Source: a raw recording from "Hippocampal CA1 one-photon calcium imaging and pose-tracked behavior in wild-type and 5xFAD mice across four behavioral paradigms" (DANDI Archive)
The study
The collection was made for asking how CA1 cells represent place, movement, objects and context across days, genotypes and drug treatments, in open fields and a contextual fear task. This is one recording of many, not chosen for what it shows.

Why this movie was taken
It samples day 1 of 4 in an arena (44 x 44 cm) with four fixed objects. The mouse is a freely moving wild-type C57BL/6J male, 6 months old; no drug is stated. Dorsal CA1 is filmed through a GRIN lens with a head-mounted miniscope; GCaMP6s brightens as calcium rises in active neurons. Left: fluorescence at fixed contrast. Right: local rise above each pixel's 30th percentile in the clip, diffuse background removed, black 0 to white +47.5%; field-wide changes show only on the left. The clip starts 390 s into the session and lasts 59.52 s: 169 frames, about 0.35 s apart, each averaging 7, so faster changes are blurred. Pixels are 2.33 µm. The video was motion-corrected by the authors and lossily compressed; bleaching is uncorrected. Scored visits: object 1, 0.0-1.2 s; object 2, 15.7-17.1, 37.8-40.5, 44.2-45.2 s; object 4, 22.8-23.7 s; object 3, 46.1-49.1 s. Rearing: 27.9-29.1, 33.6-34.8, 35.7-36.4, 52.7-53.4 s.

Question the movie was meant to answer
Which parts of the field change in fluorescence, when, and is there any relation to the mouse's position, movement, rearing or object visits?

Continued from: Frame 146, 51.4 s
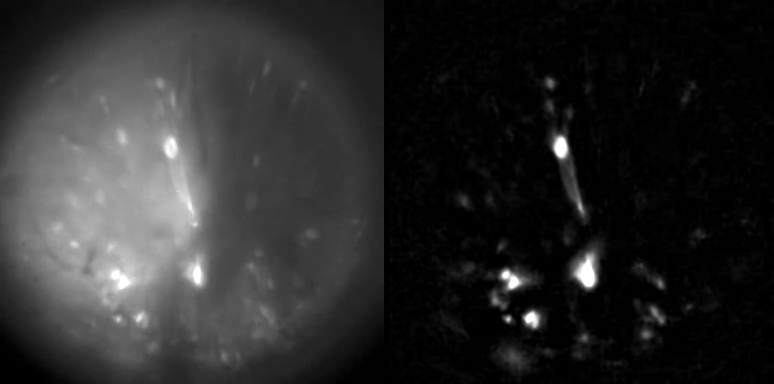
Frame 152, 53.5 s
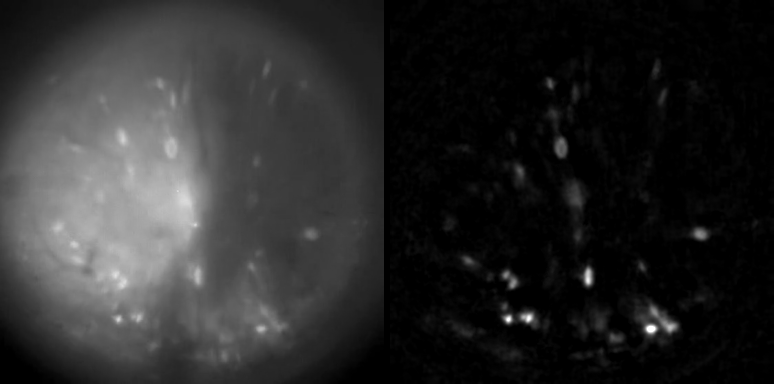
CA1 lets its last round of bursts decay, a decline that starts before the rear scored at 52.7 s, while a few dim-side cells take over. The margin cell dims in place from a solid oval to a ring by 52.1-52.8 s, as expected of a soma whose nucleus excludes GCaMP, and its tail weakens alongside. This supports a burst in a soma and process over a focus artefact. Below the margin's foot, the compact body loses its haze by 52.4 s and shrinks to a narrow core, and the touching cells low in the bright tissue fade too.

On the dim side, one cell near the outer edge strengthens gradually from about 52.1 s, and an elongated body lower down builds from 52.4 s, so rearing did not start either. A compact cell beside it jumps only at 53.5 s, as the rear ends. The soft oval replacing the tail at 53.1-53.5 s could be an out-of-focus cell or a focus shift during the rear.

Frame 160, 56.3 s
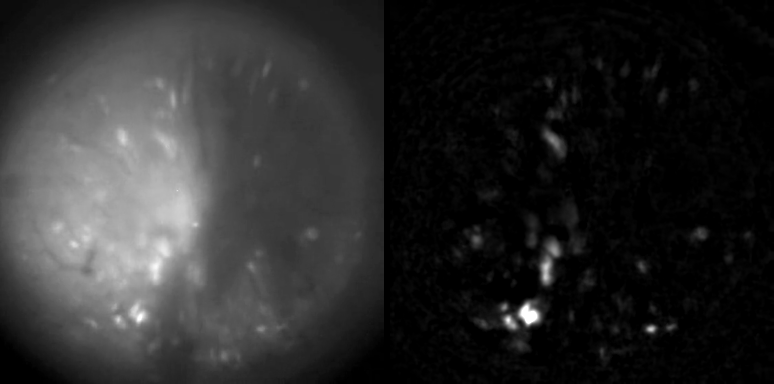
CA1 passes activity from the late-rear cells to a bright-tissue group near the margin's foot, with no visit or rear scored after 53.4 s. The touching cells low in the bright tissue flare again at 53.9 s, implying renewed firing, but subside by 55.3 s. One flare just after a rear cannot tie them to rearing. The margin ring, the narrow core below its foot and the compact dim-side cells fade at different rates, largely in place, as expected when firing stops and calcium is cleared.

Several bodies beside the margin's foot emerge from 54.9 s, and one lower down becomes a bright elongated form at 56.3 s. At the lower edge, the elongated cell that was strong through the object 3 visit, and only partly faded since, surges again at 56.0-56.3 s as its neighbours stay steady or ease. A strong new burst, perhaps with overlapping cells, is likelier than a shared focus change. It comes away from any object while the mouse is at its fastest, about 13 cm/s, so place or speed could contribute and object 3 is not required. Along the margin, though, the soft oval shifts and stretches, and an oblique body replaces the ring at 56.0 s, so tissue or focus movement probably contributes there.

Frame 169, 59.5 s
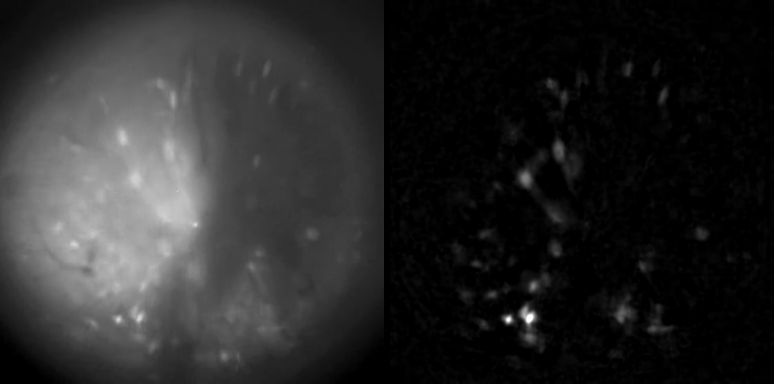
CA1 ends the clip with two neighbouring cells firing in succession, with no visit or rear scored. Along the margin, the oblique body weakens by 57.4 s as a fine streak appears higher up, so tissue or focus probably shifted. A spindle with a long curved tail stands there by 58.1 s and holds to 58.8 s. Its neighbour in the bright tissue lights at 58.8 s, peaks at 59.2 s and keeps its own tail at 59.5 s, while the first cell's tail fades. These opposite changes favour separate bursts, each probably loading a soma and dendrite.

The lower-edge burst peaks near 56.7 s and shrinks slowly to compact cores, and the elongated body near the margin's foot fades after 57.4 s, as expected from calcium clearance. A diffuse dim-side patch grows from 58.5 s, probably out-of-focus cells or processes.

Across the clip, turnover continued with or without contact or rearing, and no cell was shown to follow either reliably. Movement did matter at the level of the field: tissue fluorescence was higher when the mouse moved faster, and the active pattern changed most slowly when it nearly stopped. Individual place tuning remains untested without the mouse's track.

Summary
CA1 cells load calcium when they fire bursts, and GCaMP6s reports this as a quick rise, often within one or two frames, and a slower fade. Most are probably pyramidal, but the CAG promoter is ubiquitous, not neuron-specific [PMC8426581], so cell type is not shown. Throughout the clip a small, changing set of cells was active. About a dozen patches stood above baseline at object 1 (0.0 s), and others replaced them from 1.8 s. Groups along the bright-dim margin (12.8-15.9 s) and around its foot (18.4-20.9 s) then took turns. As the mouse nearly stopped, the whole field dimmed by about 15% (29.4 s) and the active pattern became unusually stable. New cells joined during the second rear (33.7-34.7 s). The object 3 visit coincided with some of the strongest bursts (46.4-48.5 s), and margin, lower-field and dim-side cells followed to 59.5 s. Neighbours often rose while others fell, which supports separate firing. Fine tissue detail was lost clearly only around 32-36.5 s, so focus matters most there and as it returned (36.8-37.9 s).

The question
Partly answered. Single-cell changes occurred in the bright tissue, its margin and foot, and the lower dim side throughout.

Movement: field-wide fluorescence rose with running speed in 2 s bins (correlation 0.56, above most time-shifted controls), less so without the slow stretch at 26-36 s (0.40). Five other recordings showed the same sign (0.43-0.89), one of them this mouse on day 2. Neuropil activity is a likely source. Blood flow in CA regions rises after running in rats [PMC7713412] and would, if anything, absorb light and oppose it. The number of active cells did not clearly follow speed.

Visits and rearing: no cell was shown to follow either reliably. The margin group began about three seconds before object 2 contact, and different dim-side cells flared at the first and second visits. The 33.7 s burst had no match in the first rear. Objects 1, 3 and 4 had one visit each. Position is known only as wall or centre, so place tuning needs the track.

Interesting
1. A sequence repeated on both wall-side passes by object 2: the large margin cell (12.8, 43.2 s), a bright-tissue body (17.0, 45.0 s), then a ring and core below the margin's foot (18.4, 45.7 s) as the mouse re-entered the centre. The second run was faster, and so was the mouse. Place firing along a route fits; a repeated head posture could contribute. The visit scored in the centre zone (37.8-40.5 s) lacked the margin burst. Confidence is moderate for repetition, low to moderate for place. Extract cells from the full session and test sequences against position-matched shuffles.

2. Elongated bodies and tails point toward the field centre: 62% lie within 30 degrees of the radius (33% by chance), most clearly near the centre (35.4, 48.5, 59.5 s). The pattern recurred near the centre in this mouse on day 2 and was weak or absent in four others. Off-axis GRIN aberration is worse toward the edge, so tissue arrangement, with dendrites filling during bursts, is at least as likely. Confidence in the pattern is moderate, in dendrites low. Image beads through the lens, then trace cells by two-photon z-stack.

3. Two neighbouring cells low in the bright tissue stayed raised from 46.4 s to the end. One dipped to 54.2 s and surged again at 56.3 s, away from any object; it had also burst at 6.0-8.9 s. This argues against object 3 coding and leaves place, speed or another state. Confidence is good for identity, low for meaning. Model position, speed and object together.

